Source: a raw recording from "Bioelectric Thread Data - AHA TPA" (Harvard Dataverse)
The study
Bioelectric threads are fibrin threads seeded with human iPSC-derived cardiomyocytes (WTC-GCaMP6f line), meant to carry excitation between pieces of heart tissue. In this set one isolated, Langendorff-perfused healthy rat heart received three sutures in turn; its repeated trials are not independent samples.

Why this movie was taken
It is one trial with suture 2 in the left ventricle, paced at 0.5 Hz with current raised to 0.6 mA, in a set testing delivery of threads by suturing. Left: raw fluorescence, grey (inferred green camera, gamma 0.7). Right: dF/F, 0-23.1%, square-root scale, black-purple-orange-pale yellow, against a running 4 s resting baseline, lightly smoothed, damped in dim areas. The channel mixes GCaMP6f calcium (human cells only) with weak di-4-ANEPPS voltage signal from the rat heart (1-2%, brighter on depolarisation). Eight trigger pulses: first at 0.53 s, then every 2.000 s; a pulse does not imply a response. Electrode site not recorded (probably the suture); use of a contraction blocker not recorded. Whole recording, 0-16.38 s; 546 frames of 30 ms averaged from 1 ms frames (about 273 distinct in the file). About 33 µm per displayed pixel (last logged field 10 mm), enlarged 3x. Motion is uncorrected: edge flicker may be movement, and glow beside tissue scattered light.

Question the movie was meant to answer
Does fluorescence change in the field during pacing, where, and with what timing relative to the stimuli?

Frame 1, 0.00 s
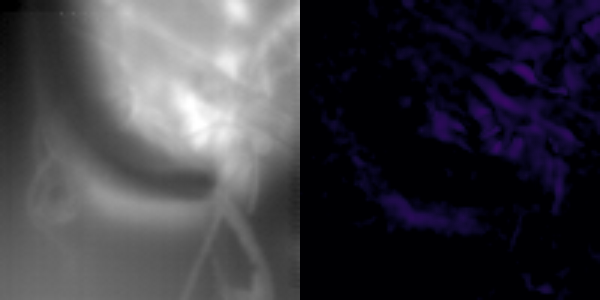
The scene is a perfused rat left ventricle, the bright tissue mass, with suture material at its margin, where strands meet and splay away into the bath. Which strands carry human cells cannot be told from shape alone. In the ventricle, rat myocytes pass depolarisation to one another through gap junctions, and each action potential admits calcium that triggers contraction. The thread's iPSC-derived cardiomyocytes should do the same along the fibrin, provided they survived suturing and touch one another. Only these human cells carry GCaMP6f, so a bright, slowly decaying transient on a strand would point to them, whereas rat muscle should contribute only a 1-2% di-4-ANEPPS voltage change, plus movement. Pacing asks whether either tissue answers each pulse; coupling between them would need separate proof.

The first trigger is still half a second away, so nothing here is evoked by this train. The ventricle shows weak, patchy dF/F in streaks along tissue texture and near the suture junction, while the free strands are nearly dark. The streaks probably reflect slight displacement or residual intrinsic activity, since a perfused rat heart can beat by itself. The curved band beside the heart also changes faintly; it may be an out-of-focus rim of the ventricle or light scattered from it. The human cells show no clear calcium transient yet.

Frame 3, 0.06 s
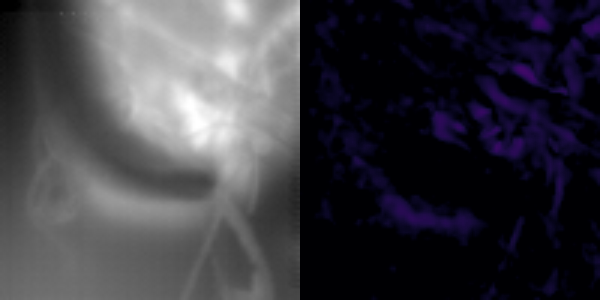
The heart and thread remain without a resolved beat or calcium transient over these 60 ms, still well before the first trigger. The ventricular streaks keep their positions and shift only slightly in strength, some fading while others hold. A wave in rat ventricle typically crosses several millimetres in tens of milliseconds, so a fresh action potential should have brightened connected muscle broadly within this window, and none does. Fixed, texture-following streaks fit a small tissue displacement from the resting baseline better than spreading depolarisation.

The strand beside the suture junction weakens and returns from one frame to the next, and a faint line appears along a free strand. GCaMP6f in human cardiomyocytes usually takes hundreds of milliseconds to decay, so this flicker is too quick for a calcium transient and probably reflects slight strand movement. It gives a sense of the background any paced response must exceed.

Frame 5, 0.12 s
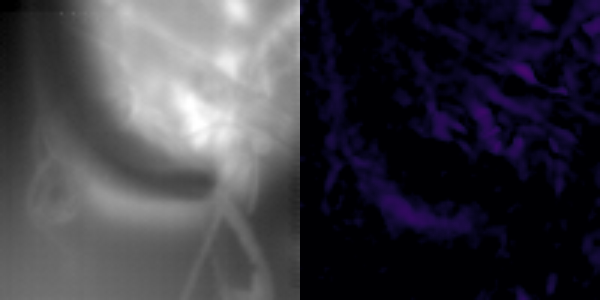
The ventricle and thread are still at rest, about 0.4 s before the first trigger, with no upstroke in either. The same weak patches have now stayed lit on the heart for 120 ms. Rat ventricular action potentials are short, typically repolarising largely within several tens of milliseconds, so one beat should have visibly risen or faded in that time. This persistence weakens the idea that the patches are a depolarisation and favours a small, lasting offset of the tissue from its resting position.

The strand beside the suture junction dims along its lower length, and the faint line on the free strand is gone. Neither change shows the fast rise and slow decay expected of GCaMP6f in human cardiomyocytes. The tail of an earlier calcium transient cannot be fully excluded near the junction, but so brief a record gives no positive sign of one.

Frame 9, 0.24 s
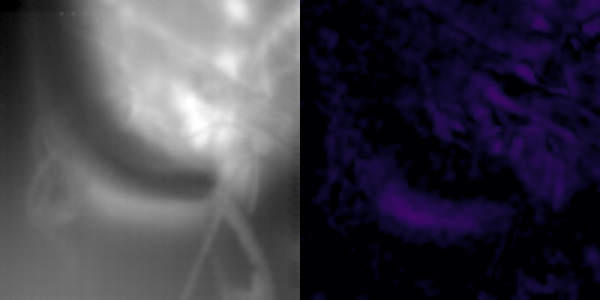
The rat ventricle fires a spontaneous beat here. Fluorescence jumps by about 0.8% across the visible muscle and by somewhat more at the suture junction, peaks at 0.18 s and has mostly faded by 0.24 s, all before the first trigger at 0.53 s, so this train did not evoke it. The small, broad rise and rapid fall fit a di-4-ANEPPS report of a short rat action potential, about 80 ms to 90% repolarisation in isolated hearts (PMC13608525). At typical conduction speeds, a wave would cross this 10 mm field in under 20 ms, less than one 30 ms frame, so its origin and direction are unresolved. The fixed streaks persist through the flash, supporting a separate displacement offset.

The open bath and the free strands show no matching flash, which argues against a change in illumination. The band beside the heart rises and falls with the muscle, and at least as strongly, so it is probably out-of-focus ventricle or light thrown from it. The junction keeps a slight residue, but so does the band, and the free strands stay nearly dark; neither shows a distinct, slow GCaMP6f transient from human cells.

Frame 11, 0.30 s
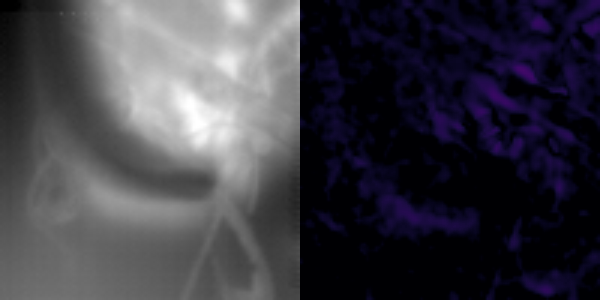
The rat ventricle is finishing its recovery from the spontaneous beat, still about 0.23 s before the first trigger. The diffuse signal around the suture junction shrinks to a few patches by 0.30 s, as expected when short rat action potentials repolarise and the di-4-ANEPPS signal falls. The texture-following streaks on the heart hold or strengthen slightly, so they do not follow this decay and still fit displaced tissue better. The band beside the heart fades in step with the junction, as it should if it carries light from the same ventricle.

Below the junction, the free strands gain faint, narrow signal at their fork and on the lower cross-strand, about 90 ms after the flash peaked. That delay would suit a tug from the contracting ventricle, if contraction was not blocked. An early GCaMP6f rise in human cardiomyocytes is also possible, but it should fill the strand and last hundreds of milliseconds, and this signal is barely above earlier flicker.

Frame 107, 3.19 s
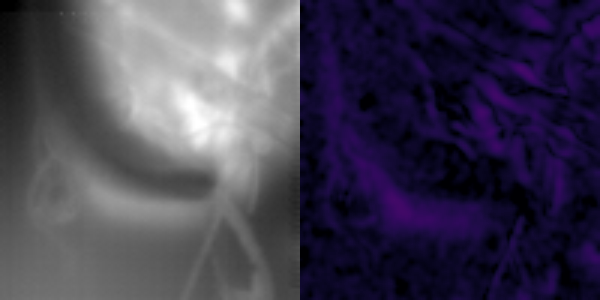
The rat ventricle keeps its own beat through the first two triggers. Muscle, junction and band flash briefly with each beat, by about 0.6-0.9% in muscle, as di-4-ANEPPS depolarisation should. One beat at 0.45 s comes early, 0.27 s after the last, and a 0.42 s pause follows; thereafter beats recur about every 0.34 s. The early beat precedes the pulse at 0.53 s, so it was probably an ectopic beat with its pause, not a response. The pulse at 2.53 s falls just before a beat that was already due, so it shows no capture.

Between 3.07 and 3.13 s the junction streaks rearrange abruptly, then partly return by 3.19 s. This is 0.15-0.2 s after the flash at 2.92 s, so it probably reflects tissue moving with that beat; contraction was not fully blocked.

More slowly, the band and ventricular streaks brighten until about 2.9 s and then fall. In other trials of this suture, unpaced ones included, a similar fall recurs about every 8.1 s, so it is probably a slow mechanical shift of the heart, perhaps from perfusion, and neither calcium decay nor a paced response. The free strands show only narrow lines, so the human cells have given no clear calcium transient.

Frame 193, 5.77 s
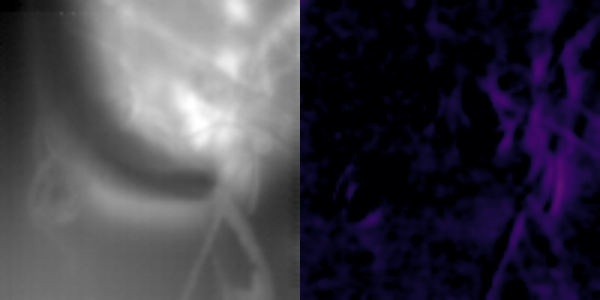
The human cells on the thread fire a large calcium transient. From about 3.5 s, GCaMP6f fluorescence rises along the thicker fork limb and the lower cross-strand, peaks near 3.8 s, halves by about 4.0 s and leaves a faint tail past 4.6 s. It reaches about 16% dF/F on the limb and the 23% display limit on the cross-strand, while the thinner limb shows no comparable rise. The junction end leads and the cross-strand follows about 80 ms later, roughly 4 cm/s if the field is 10 mm, so excitation probably passes from cell to cell away from the heart. It begins about 1 s after the second trigger, too late for direct capture and more like spontaneous firing.

A round focus about 0.5 mm wide then glows within the ventricle from 4.3 to 5.6 s, starting before the third trigger at 4.53 s. It stays put through several heartbeats without a dark partner beside it, which fits calcium in a clump of human cells better than displaced tissue.

The rat ventricle beats on every 0.34 s, about 180 beats/min, undisturbed by that trigger. The junction and fork strands are raised at 5.47 s, darken around the flash at 5.62 s and recover by about 5.8 s, so each beat probably tugs the suture.

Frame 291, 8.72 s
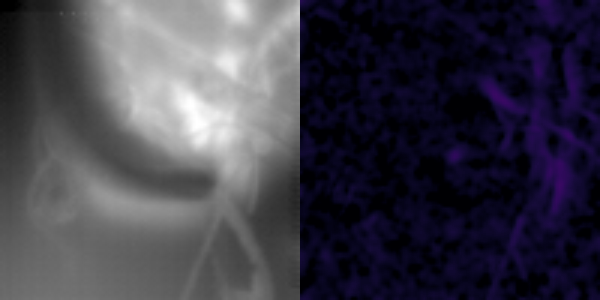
The rat heart keeps its own rhythm through the fourth and fifth triggers, at 6.53 and 8.53 s. Each beat's di-4-ANEPPS flash still follows the last by about 0.34 s, and neither pulse brings one forward. The flash at 8.63 s comes when it was due, so its 0.1 s delay from the pulse is not a capture latency. The pulse fell more than 0.2 s after the previous depolarisation, when rat muscle is usually excitable again, so the stimulus probably failed to reach it or was too weak there.

The band brightens from 8.48 s and the junction darkens by 8.54 s, before that flash. This movement probably belongs to recoil from the previous beat, or to atrial contraction, and the tissue returns at 8.72 s to its 8.42 s pattern.

The free strands stay faint after both pulses, with no human-cell GCaMP6f transient. A small, weak focus near the lower edge of the ventricle, beside the junction, does brighten from about 7.6 s, peaks near 8.0 s and is fading at 8.72 s. It is compact, slow and stationary, so it may be calcium in a few human cells; it starts about 1 s after the fourth trigger, too late for direct capture.

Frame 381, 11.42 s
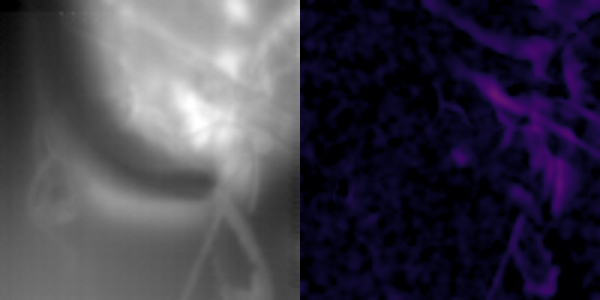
The rat heart stays regular, and the sixth trigger at 10.53 s does not bring a beat forward: flashes continue about every 0.34 s, including one on schedule at 11.30 s. The junction darkens at 11.24-11.27 s, before that flash, so this movement is probably late recoil from the previous beat or an atrial pull. It therefore does not weaken the reading of the flash as di-4-ANEPPS depolarisation. The tissue fails to return to its 11.12 s state because a slower shift is added: band and ventricular streaks brightened until about 10.9 s and have dropped by 11.42 s, about 8.1 s after the same fall near 3.2 s.

The compact focus in the ventricle brightens again from 9.3 s, peaks near 9.8 s and fades over about half a second. It returns about 4.9 s after its previous peak, at a different delay from the pulses, which fits spontaneous calcium release in human cells. The weaker focus near the lower edge also rises from about 11.2 s.

The free strands show mostly heartbeat-linked outlines. By 11.42 s, however, new signal appears where the thicker fork limb leaves the junction. It may be the foot of a GCaMP6f transient, although a tug could still explain so small a rise.

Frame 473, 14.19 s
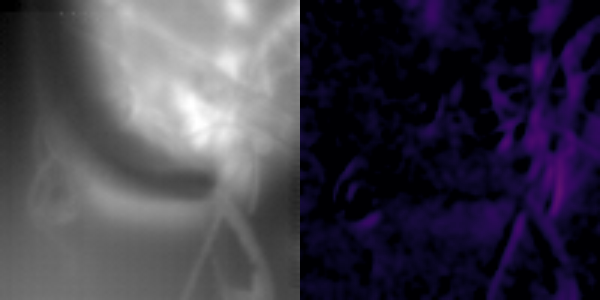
The human cells on the thread fire a second large calcium transient, 7.9 s after the first. GCaMP6f fluorescence rises from about 11.4 s at the junction end of the thicker limb, reaches the cross-strand about 80 ms later, peaks near 11.7 s, halves by 11.9 s and leaves a tail past 12.5 s. Its size, route and order match the first, so the same connected cells probably fired again from the same end. It begins about 0.9 s after the sixth trigger, again too late for direct capture. The seventh trigger, at 12.53 s, evokes no comparable strand rise by 14.19 s.

The rat ventricle still beats on its own about every 0.34 s, near 180 beats/min, and the seventh trigger does not shift it. The junction and free strands fade by 13.95 s, then darken while an adjoining muscle strip brightens at 14.01-14.07 s, and recover by 14.16-14.19 s. This reciprocal exchange again favours contraction tugging the suture. The diffuse flash over muscle and band at 13.98-14.01 s fades faster than the strip's and fits di-4-ANEPPS depolarisation; the junction fading before it probably belongs to recoil from the previous beat or an atrial pull.

Between transients the strands only follow the heartbeat, reappearing within about 60 ms, which fits passive pulling.

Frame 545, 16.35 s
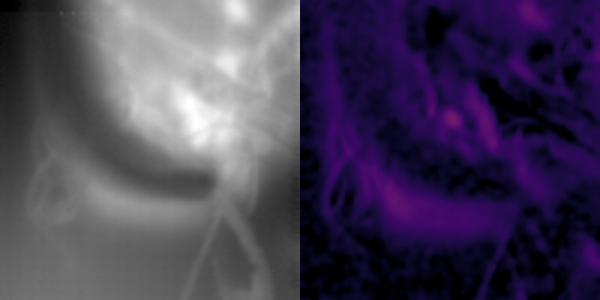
The rat ventricle goes on beating by itself past the eighth and last trigger at 14.53 s, about 0.34 s per cycle, with no beat brought forward. The band fades to 16.11-16.17 s and regrows, while the junction strands strengthen and then weaken, so the two again change in opposition. The muscle and band flash together at 16.32 s, when the next depolarisation was due; the regrowth before it probably belongs to the previous beat's recoil or an atrial pull.

A compact focus in ventricular muscle beside the suture lights for the third time. It rises from about 15.5 s, peaks near 16.0 s, about 5% above the surrounding muscle, and is fading at 16.35 s. It holds its place through the beats and outlasts them, unlike the muscle streaks, and no dark edge accompanies it. That makes GCaMP6f calcium in a clump of human cells in or on the wall likely, although their identity is not proved. The rise starts about 1 s after the pulse, but earlier ones kept no fixed delay, so spontaneous firing is likelier than capture.

The free strands give no transient after this trigger. Across the train the ventricle's beats stay on their own schedule, so the pulses did not capture it, and no exchange of excitation between heart and thread is shown.

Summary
The rat ventricle and the human cells on the thread run on separate rhythms. The heart beat on its own throughout, every 0.335 s (about 180/min) after one early beat at 0.45 s. Each beat gave a brief flash of about 0.8% over muscle, absent from the open bath, which fits di-4-ANEPPS depolarisation; movement of muscle, junction and strands followed. A slower shift of the heart, about 8.1 s apart, was added.

Twice the thicker fork limb and the lower cross-strand gave a large transient, about 16% dF/F on the limb and at least 23% on the cross-strand. It began near 3.5 s and 11.4 s, peaked near 3.8 s and 11.7 s, halved about 0.2 s later and left a faint tail. Those amplitudes and kinetics fit GCaMP6f calcium in living human cardiomyocytes, released when an action potential opens calcium channels. Both times the junction end led and the cross-strand followed about 80 ms later. A compact focus in the ventricle also brightened three times (peaks near 4.9, 9.8 and 16.0 s), and a weaker one near its lower edge three times (about 3.8, 8.0 and 11.6 s). Both are probably small groups of human cells.

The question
Largely answered for this field. Fluorescence changes over muscle, junction and band with the intrinsic heartbeat, much more strongly on the free strands at 3.5-4.2 s and 11.4-12.1 s, and weakly at the two foci. The ventricle was not captured: its beats kept their schedule, so from the second pulse to the eighth the delay to the next beat only drifted, from about 50 to 120 ms. The strand transients begin about 1.0 s and 0.9 s after triggers 2 and 6, too late for direct capture, and none follows the other six. Spontaneous human-cell activity is therefore likelier than pacing. Capture outside the field is not excluded. Transfer of excitation between thread and heart is not shown.

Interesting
1. The strand transients are 7.9 s apart, close to four pacing intervals, but this looks like coincidence. The same strand fired once in an unpaced trial, and in the next paced trial fired at intervals of about 10.9 and 4.3 s. Slow, irregular automaticity is likely. Confidence is moderate to high. Record several minutes unpaced, then vary the pacing period.

2. Excitation seems to travel along the thread away from the heart, at about 4 cm/s if the field is 10 mm. The same order appears in three other trials. Such slow spread fits immature human cells; in engineered tissue from a WTC GCaMP6f line, action potentials still needed L-type calcium current (PMC10932571). The weaker focus rose about 0.2 s before both strand transients, but also once alone, near 7.8 s, so a heart-side starting point is only a guess. Confidence is moderate to high for direction and low for the source. Map activation in the 1 ms frames, then repeat with a gap-junction blocker or a cut strand.

3. The heart's slow shift fell shortly before both transients (near 3.2 and 11.3 s). Stretch can excite myocardium through stretch-activated channels (PMC10952556), so a tug might trigger the human cells. However, a similar 8.1 s shift occurs in other trials without a strand transient, so coincidence is likelier. Confidence in a tug is low. Log perfusion pressure and ECG, then compare blebbistatin with controlled stretch.

